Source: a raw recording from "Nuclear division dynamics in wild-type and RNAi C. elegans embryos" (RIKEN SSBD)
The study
A collection of 3D time-lapse recordings of early C. elegans embryos, either wild type or with one gene silenced by RNAi, made to measure nuclear division dynamics.

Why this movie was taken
It is one recording of many, not chosen for what it shows, and may be uneventful. It shows one embryo after RNAi of klp-19 (Y37D8A.14), a gene whose name denotes a kinesin-like protein; the record also lists a second klp-19 recording and wild-type (N2) ones. Imaging is label-free DIC: there is no fluorescent marker, and grey levels reflect optical relief, not the amount of any molecule. The six panels are six focal planes of the same embryo, 3.5 µm apart, in reading order, so a nucleus can pass from one panel to the next; material between planes may be missed. There are 180 frames, 40 s apart, from 0 to 119.3 min; time since fertilisation is not recorded. Scale is 0.158 µm per pixel; no scale bar or clock is visible. Anterior is not marked. Each frame was shrunk and divided by its median brightness, so overall brightness changes are not meaningful. 17 frames are missing from this copy and appear black; these are not biological events.

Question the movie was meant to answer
When and where do nuclei divide in an early embryo after klp-19 RNAi, and do the dynamics differ from wild type?

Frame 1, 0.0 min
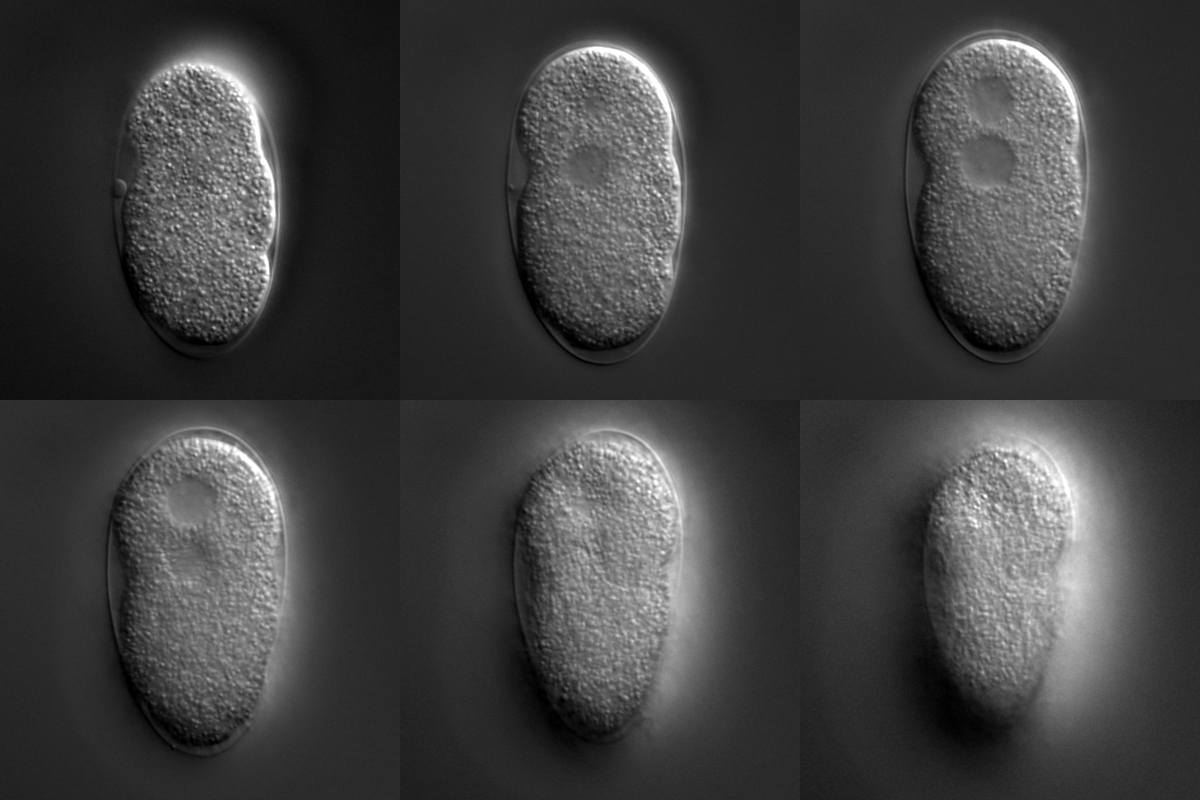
This is a one-cell C. elegans zygote inside its eggshell, before its first mitosis. Yolk granules give the cytoplasm its rough DIC texture, while the two pronuclei exclude them and appear as smooth discs, so nuclei can be followed without a label. Normally the sperm's centrosomes polarise the cortex and nucleate the microtubules that draw the maternal pronucleus to the paternal one. The joined pair then centres and rotates, and the spindle divides the cell into a larger anterior AB and a smaller posterior P1.

KLP-19 is a kinesin-4 chromokinesin. In other work it pushes chromosomes away from spindle poles, helping them align and attach correctly, and acts at the spindle midzone. Its depletion might therefore disturb segregation, leaving lagging chromatin or misshapen nuclei.

Here the zygote is in late pronuclear migration: both pronuclei are intact and close together in the same half, but still separate. A pseudocleavage furrow indents the cortex beside the more central one. The pronuclei usually meet posteriorly, and the cortex is smooth around their end but indented further away, so their end is probably posterior and the more central pronucleus probably maternal. Only two pronuclei are evident, with no clear defect so far.

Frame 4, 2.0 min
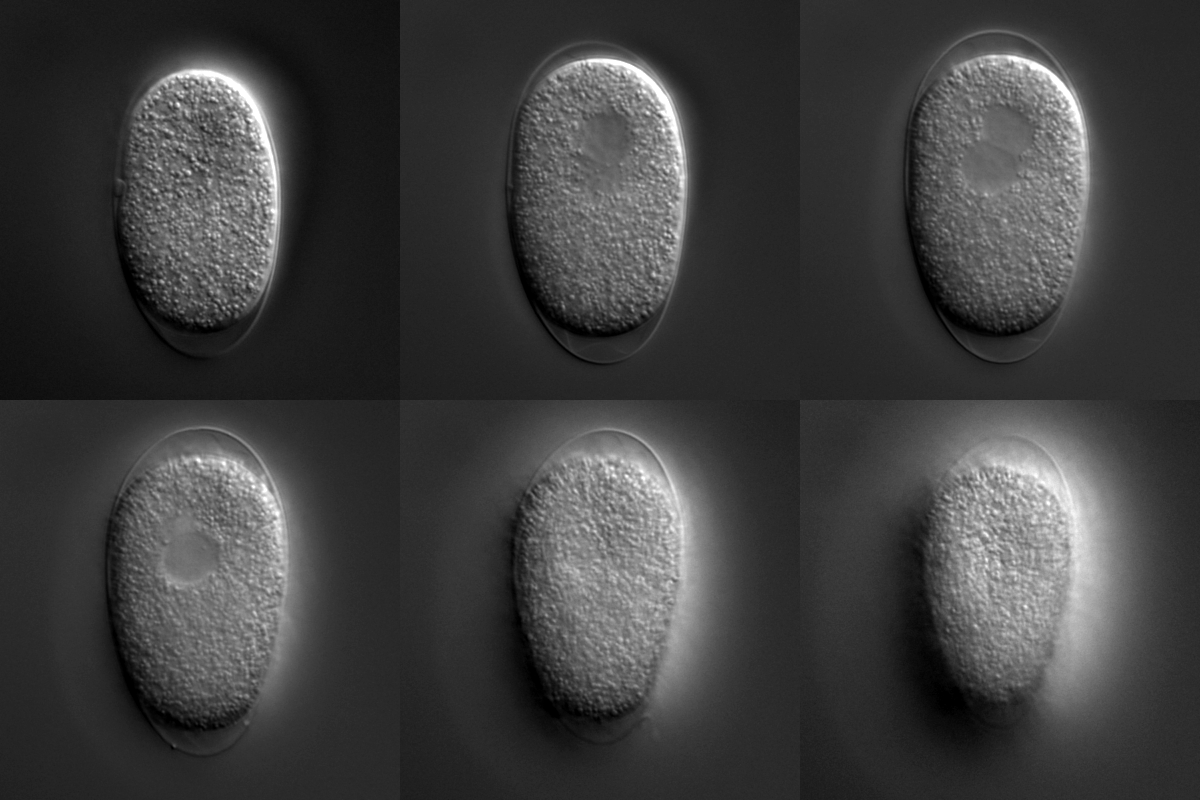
The pronuclei have met, and the joined pair is now centring and rotating. By 0.7 min they are pressed together along a flattened interface. The pair then moves a few micrometres toward the middle of the cell, supporting the earlier view that its starting end is posterior. The line joining the pronuclei tilts off the long axis and also turns in depth: the probable paternal pronucleus now reaches shallower focal planes, the probable maternal one deeper. In wild type, dynein pulling on microtubules from centrosomes between the pronuclei drives these movements, bringing the centrosomes onto the long axis; they are not resolved here.

The pseudocleavage furrow relaxes mostly within 40 s, probably as actomyosin contractility subsides. The cell then smooths and shortens, leaving gaps at both shell ends while filling it sideways, so its contents have probably redistributed. Both pronuclei remain intact, so KLP-19's chromosome functions are not yet tested, and this stage looks normal.

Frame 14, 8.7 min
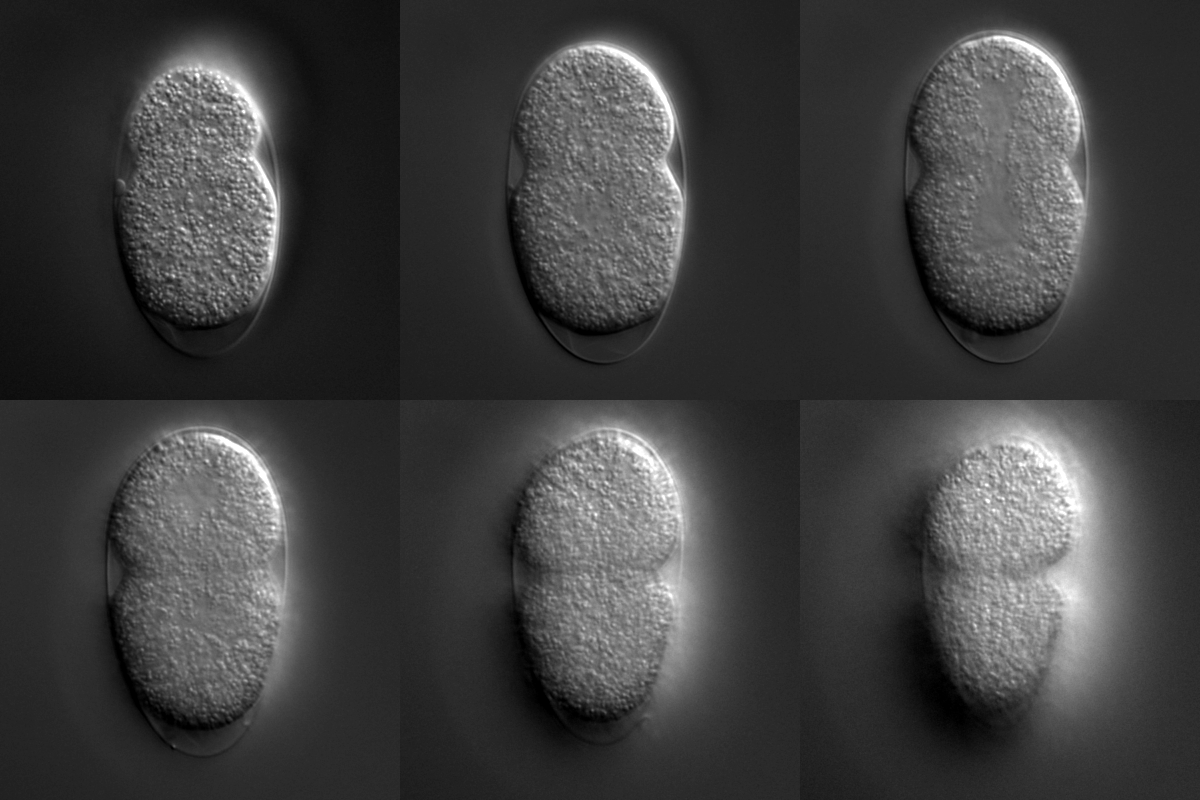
The zygote has passed through mitosis and is now cleaving asymmetrically. By 3.3–4.0 min the pronuclei are centred and sit side by side mostly in depth, across the long axis, as expected once rotation has put the centrosomes along it. Their outlines fade by 5.3 min, marking nuclear envelope breakdown. By 7.3 min a yolk-free spindle region stretches along the long axis. At 8.7 min a clear zone, probably an aster, occupies each half, with a narrow bridge between them, as in late anaphase or telophase.

The furrow forms within 1.3 min as the cell lengthens to fill the shell gap at the pronuclei's starting end. It lies nearer that end, so the smaller presumptive P1 is forming there, supporting the posterior assignment. In wild type, stronger cortical pulling displaces the spindle posteriorly, and spindle signals place the RhoA-driven actomyosin ring.

The spindle therefore elongates without obvious delay. DIC does not resolve the chromosomes, so lagging chromatin after KLP-19 depletion cannot be excluded; reforming nuclei will be more telling.

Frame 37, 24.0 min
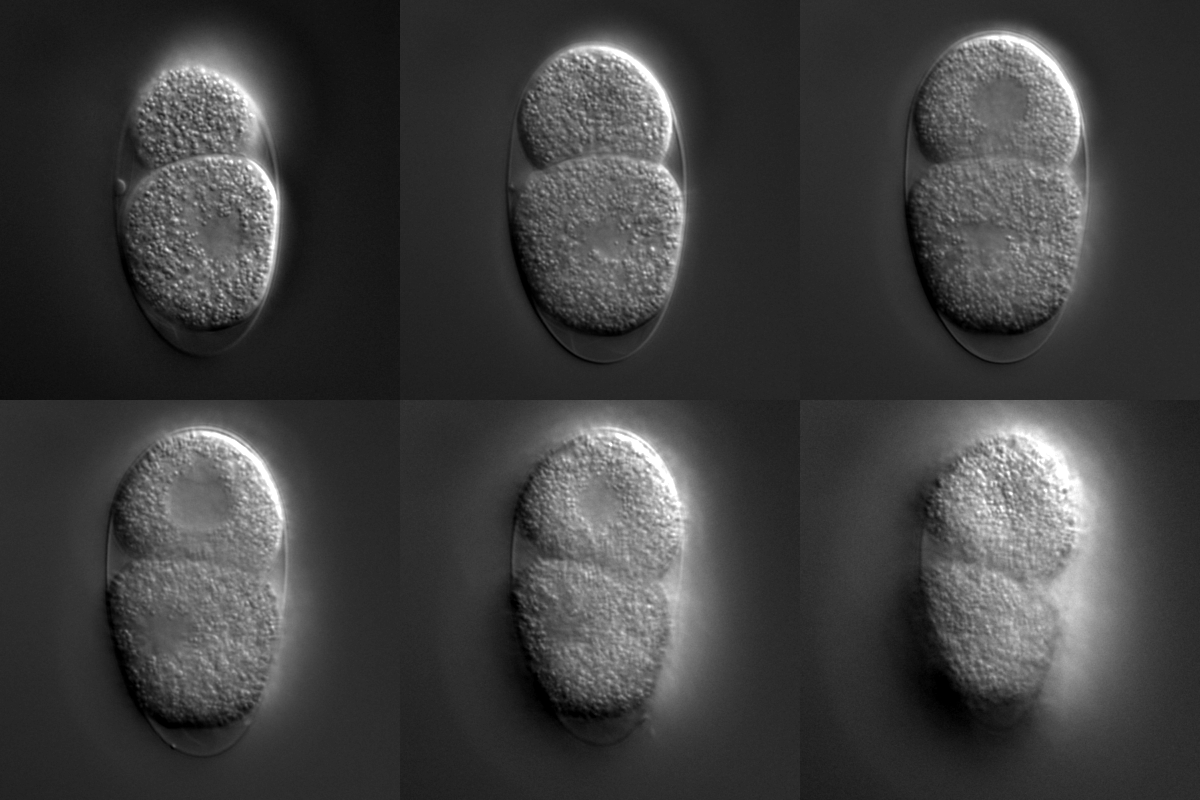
The embryo has completed its first division and spent an interphase as two cells, and the larger presumptive AB is now in mitosis ahead of P1. By 14.0 min a complete boundary separates them and a smooth nucleus has re-formed in each. Both nuclei enlarge through 21.3 min, with P1's moving from the posterior cortex toward its cell's middle; in wild type, dynein acting on centrosomal microtubules centres and rotates this nucleus.

AB's round nucleus is intact at 21.3 min but gone by 24.0 min, replaced by yolk-free regions running obliquely through several planes, probably a spindle and its asters lying across the long axis. P1's nucleus remains visible. AB-first division is normal, reflecting PAR-dependent cell-cycle differences. AB also bulges into P1, probably from mitotic rounding.

One main nucleus per daughter means the first segregation was not grossly disrupted; small micronuclei or aneuploidy after KLP-19 depletion could still escape DIC.

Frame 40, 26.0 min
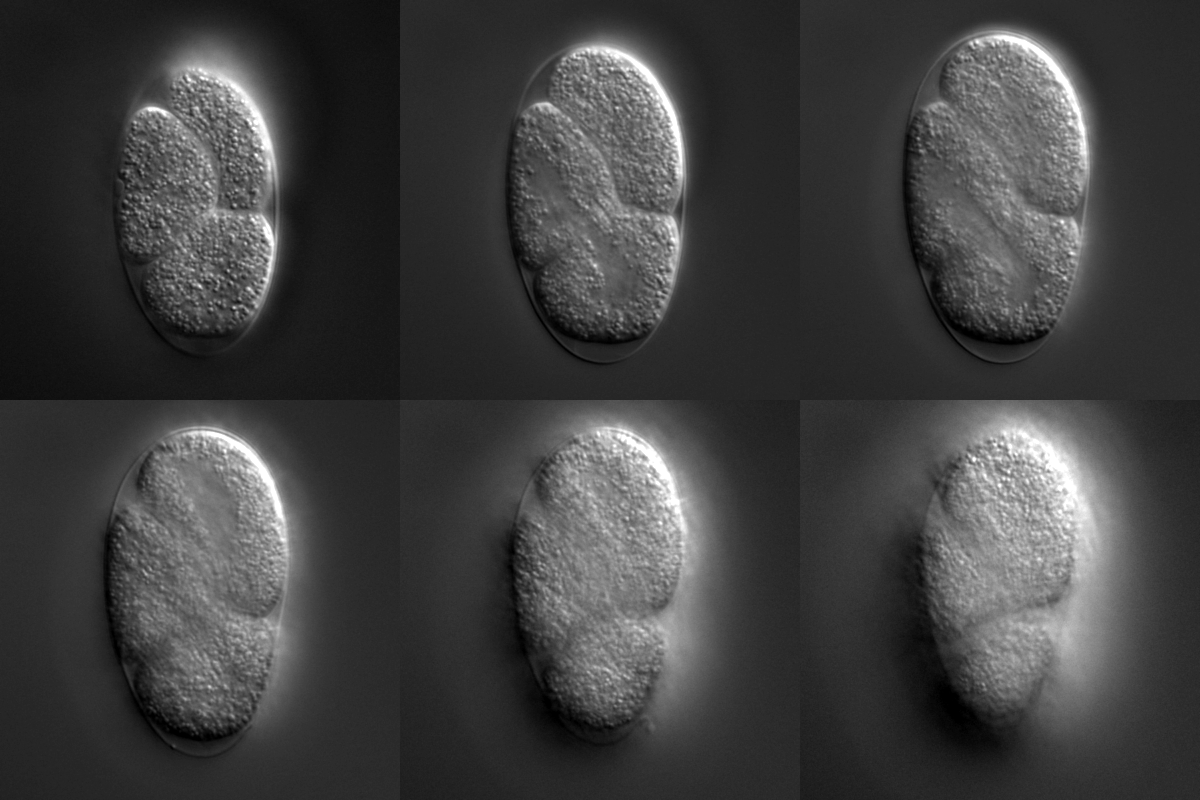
AB is now in late anaphase or telophase and cleaving obliquely, while P1 has entered mitosis about two minutes behind it. AB's yolk-free spindle zones have separated toward opposite ends of the stretched cell. A furrow notches its free side between them, separating a posterior lobe, the presumptive ABp, from the presumptive ABa, which keeps the anterior end. Cleavage may still be incomplete in the deeper planes.

The posterior daughter has pushed along one flank of P1, displacing P1 toward the other. In wild type, the elongating AB spindle does not fit across the narrow eggshell, so it skews and helps establish the dorsoventral axis, with ABp marking dorsal. The same constraint probably acts here.

P1's round nucleus has given way to an elongated clear zone, consistent with envelope breakdown and spindle assembly. The short AB–P1 delay and skewing look normal, so klp-19 RNAi has not visibly blocked spindle elongation or furrowing; DIC cannot show whether AB's chromosomes segregated cleanly.

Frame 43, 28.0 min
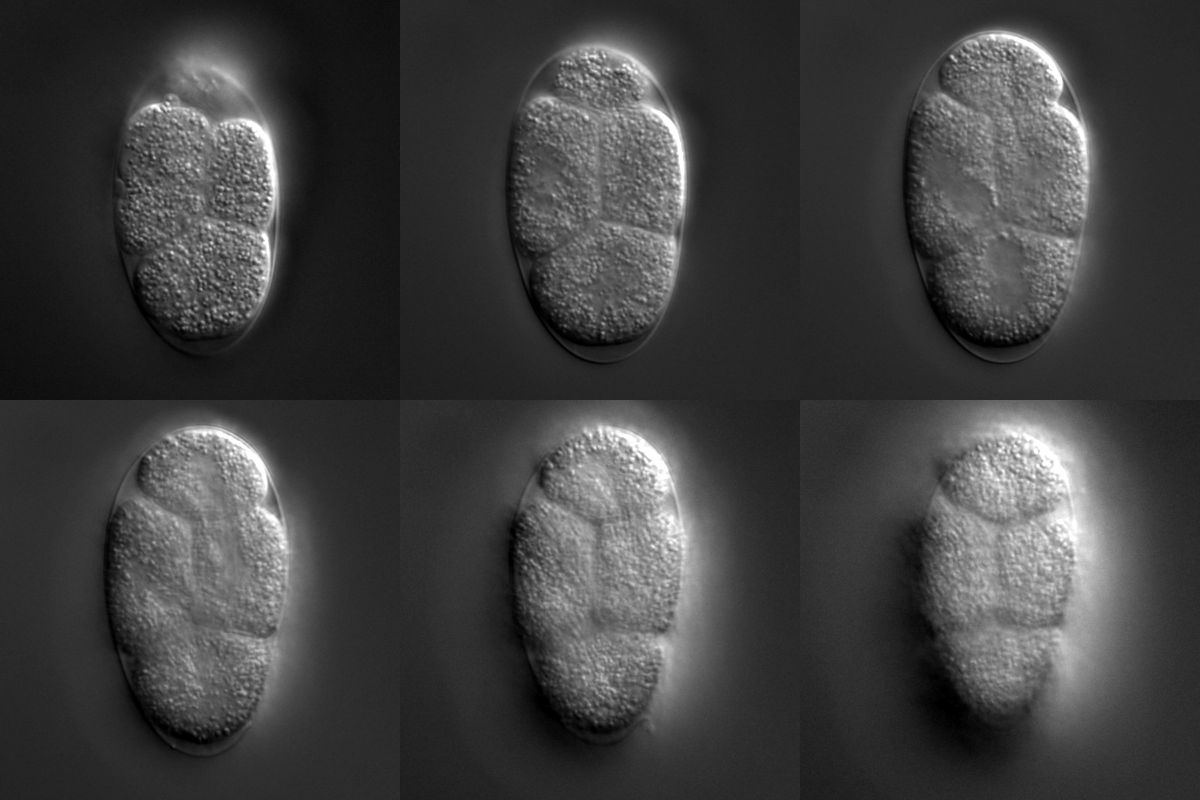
The embryo has reached the four-cell stage: AB has finished cleaving and P1 is now dividing asymmetrically along the anterior–posterior axis. By 27.3 min a boundary separates ABp from ABa, confirming the earlier furrow. P1's clear spindle region has lengthened along its cell. Within the next 40 s, furrows cut in near its posterior end, separating a small presumptive P2 from a larger EMS. Clear cytoplasm still seems to connect them in the middle planes, so abscission is unlikely to be complete.

The unequal sizes, the two-minute lag behind AB and the diamond arrangement all fit wild type, where PAR polarity and nuclear–centrosome rotation set P1's spindle position.

Smooth zones, probably re-forming nuclei, now lie near the ABa–ABp boundary. In other C. elegans embryos, trailing chromatin can hold daughter nuclei near the cleavage plane, which could occur after KLP-19 depletion. Normal telophase positioning or spindle remnants could look similar, so no segregation defect is established yet.

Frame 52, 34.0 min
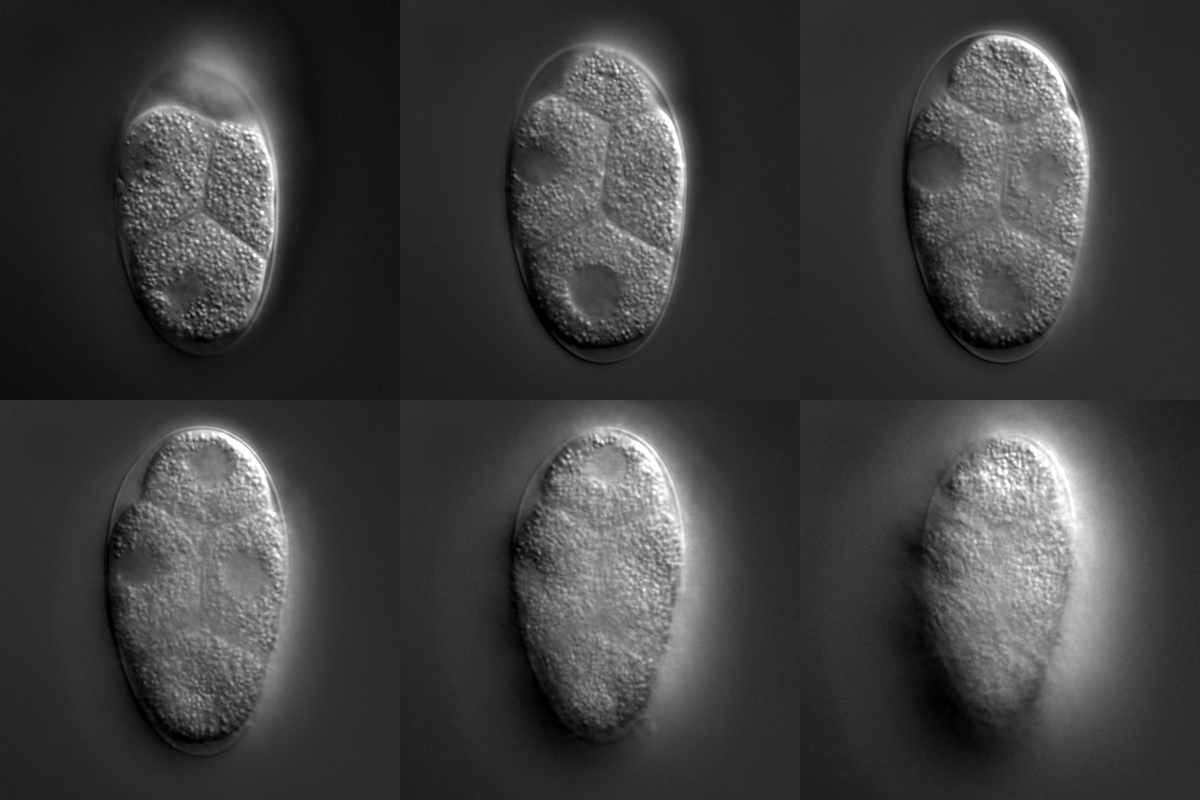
The embryo has entered four-cell interphase, with a main rounded nucleus rebuilt in every cell. In ABa and ABp, the indistinct smooth zones next to the new cleavage plane become round, yolk-free nuclei by about 30–32 min. They enlarge and move away from the boundary, ABa's into the middle of its cell and toward shallower planes, ABp's toward its outer flank. Growth probably reflects chromatin decondensation and nuclear import, and the movement microtubule pulling on centrosomes. This weakens the earlier suggestion that trailing chromatin was holding these nuclei at the boundary.

EMS and P2 follow, with smaller nuclei, P2's lying in deeper planes. A continuous boundary now separates the two cells. P2 touches both EMS and ABp; in wild type these contacts carry Wnt signalling to EMS and APX-1/Notch signalling to ABp.

A small pit beside the EMS nucleus could be a micronucleus, a centrosomal region or simply uneven yolk. Nothing grossly abnormal is established after klp-19 RNAi, though DIC cannot exclude aneuploidy.

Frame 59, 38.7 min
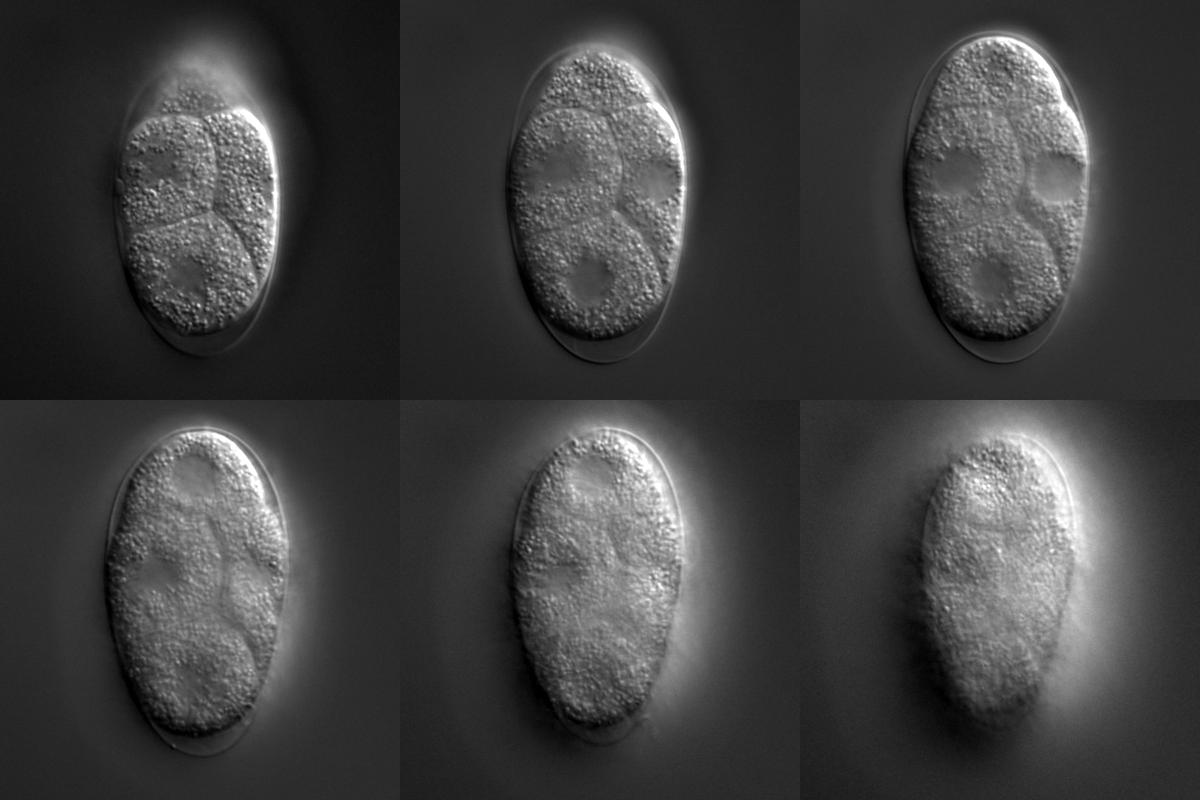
ABa and ABp have probably entered mitosis together, while EMS and P2 remain in interphase. Both AB daughters still have well-defined round nuclei at 36.0 min. By 38.7 min, ABp's is a broader, blurred yolk-free zone nearer its cell's middle, and ABa's smooth area is smaller and irregular, consistent with envelope breakdown and early spindle assembly. Missing frames hide the exact moment. EMS and P2 keep clear nuclei that have enlarged, EMS's against its outer flank.

Both AB daughters round up, probably through mitotic cortical tension. ABp bulges into EMS, and ABa draws back from the anterior shell, leaving a gap, while EMS extends a thin lobe along ABa's flank and P2 fills its end of the shell.

AB daughters dividing together before EMS and P2 matches wild type. The pit beside the EMS nucleus is no longer distinguishable, weakening the micronucleus reading; klp-19 RNAi has not visibly blocked this mitotic entry.

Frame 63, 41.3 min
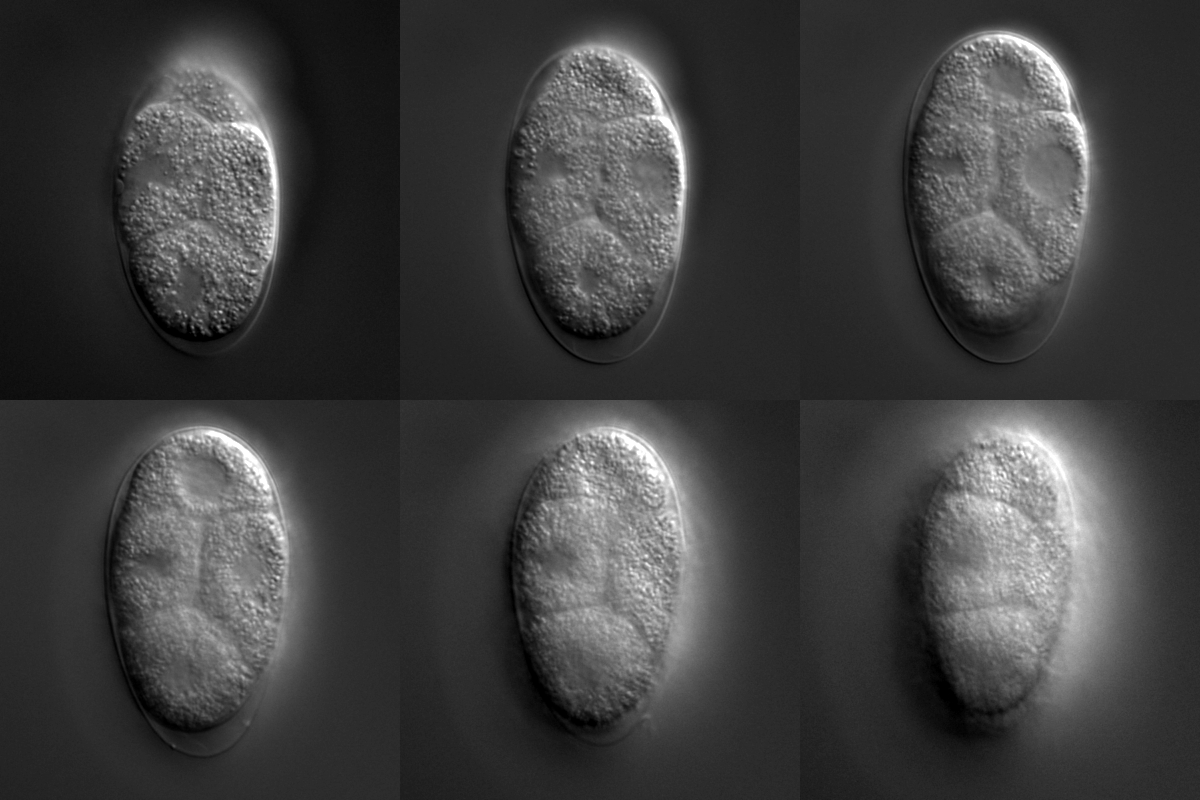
ABa and ABp are probably elongating their spindles together through the depth of the embryo and starting cytokinesis; their daughters should lie one above the other in this view. Clear zones persist in ABa's shallow planes while a broad yolk-poor region appears in its deep ones by 40–41.3 min, and ABp's central smooth area shrinks as its deep end becomes clear. ABa also pulls further from the anterior shell at mid-depth, suggesting a furrow there, but neither cleavage is established as complete.

In wild type these spindles lie roughly left–right, across the anterior–posterior axis, separating left and right daughters. The ABp–EMS boundary shifts toward ABp as EMS occupies more of the middle planes, fitting constriction or displacement of ABp.

EMS and P2 keep round, intact nuclei, P2's now reaching a shallower plane, so they still lag. After klp-19 RNAi, anaphase has not visibly stalled; chromosome segregation remains unresolved because the spindles are viewed nearly end-on.

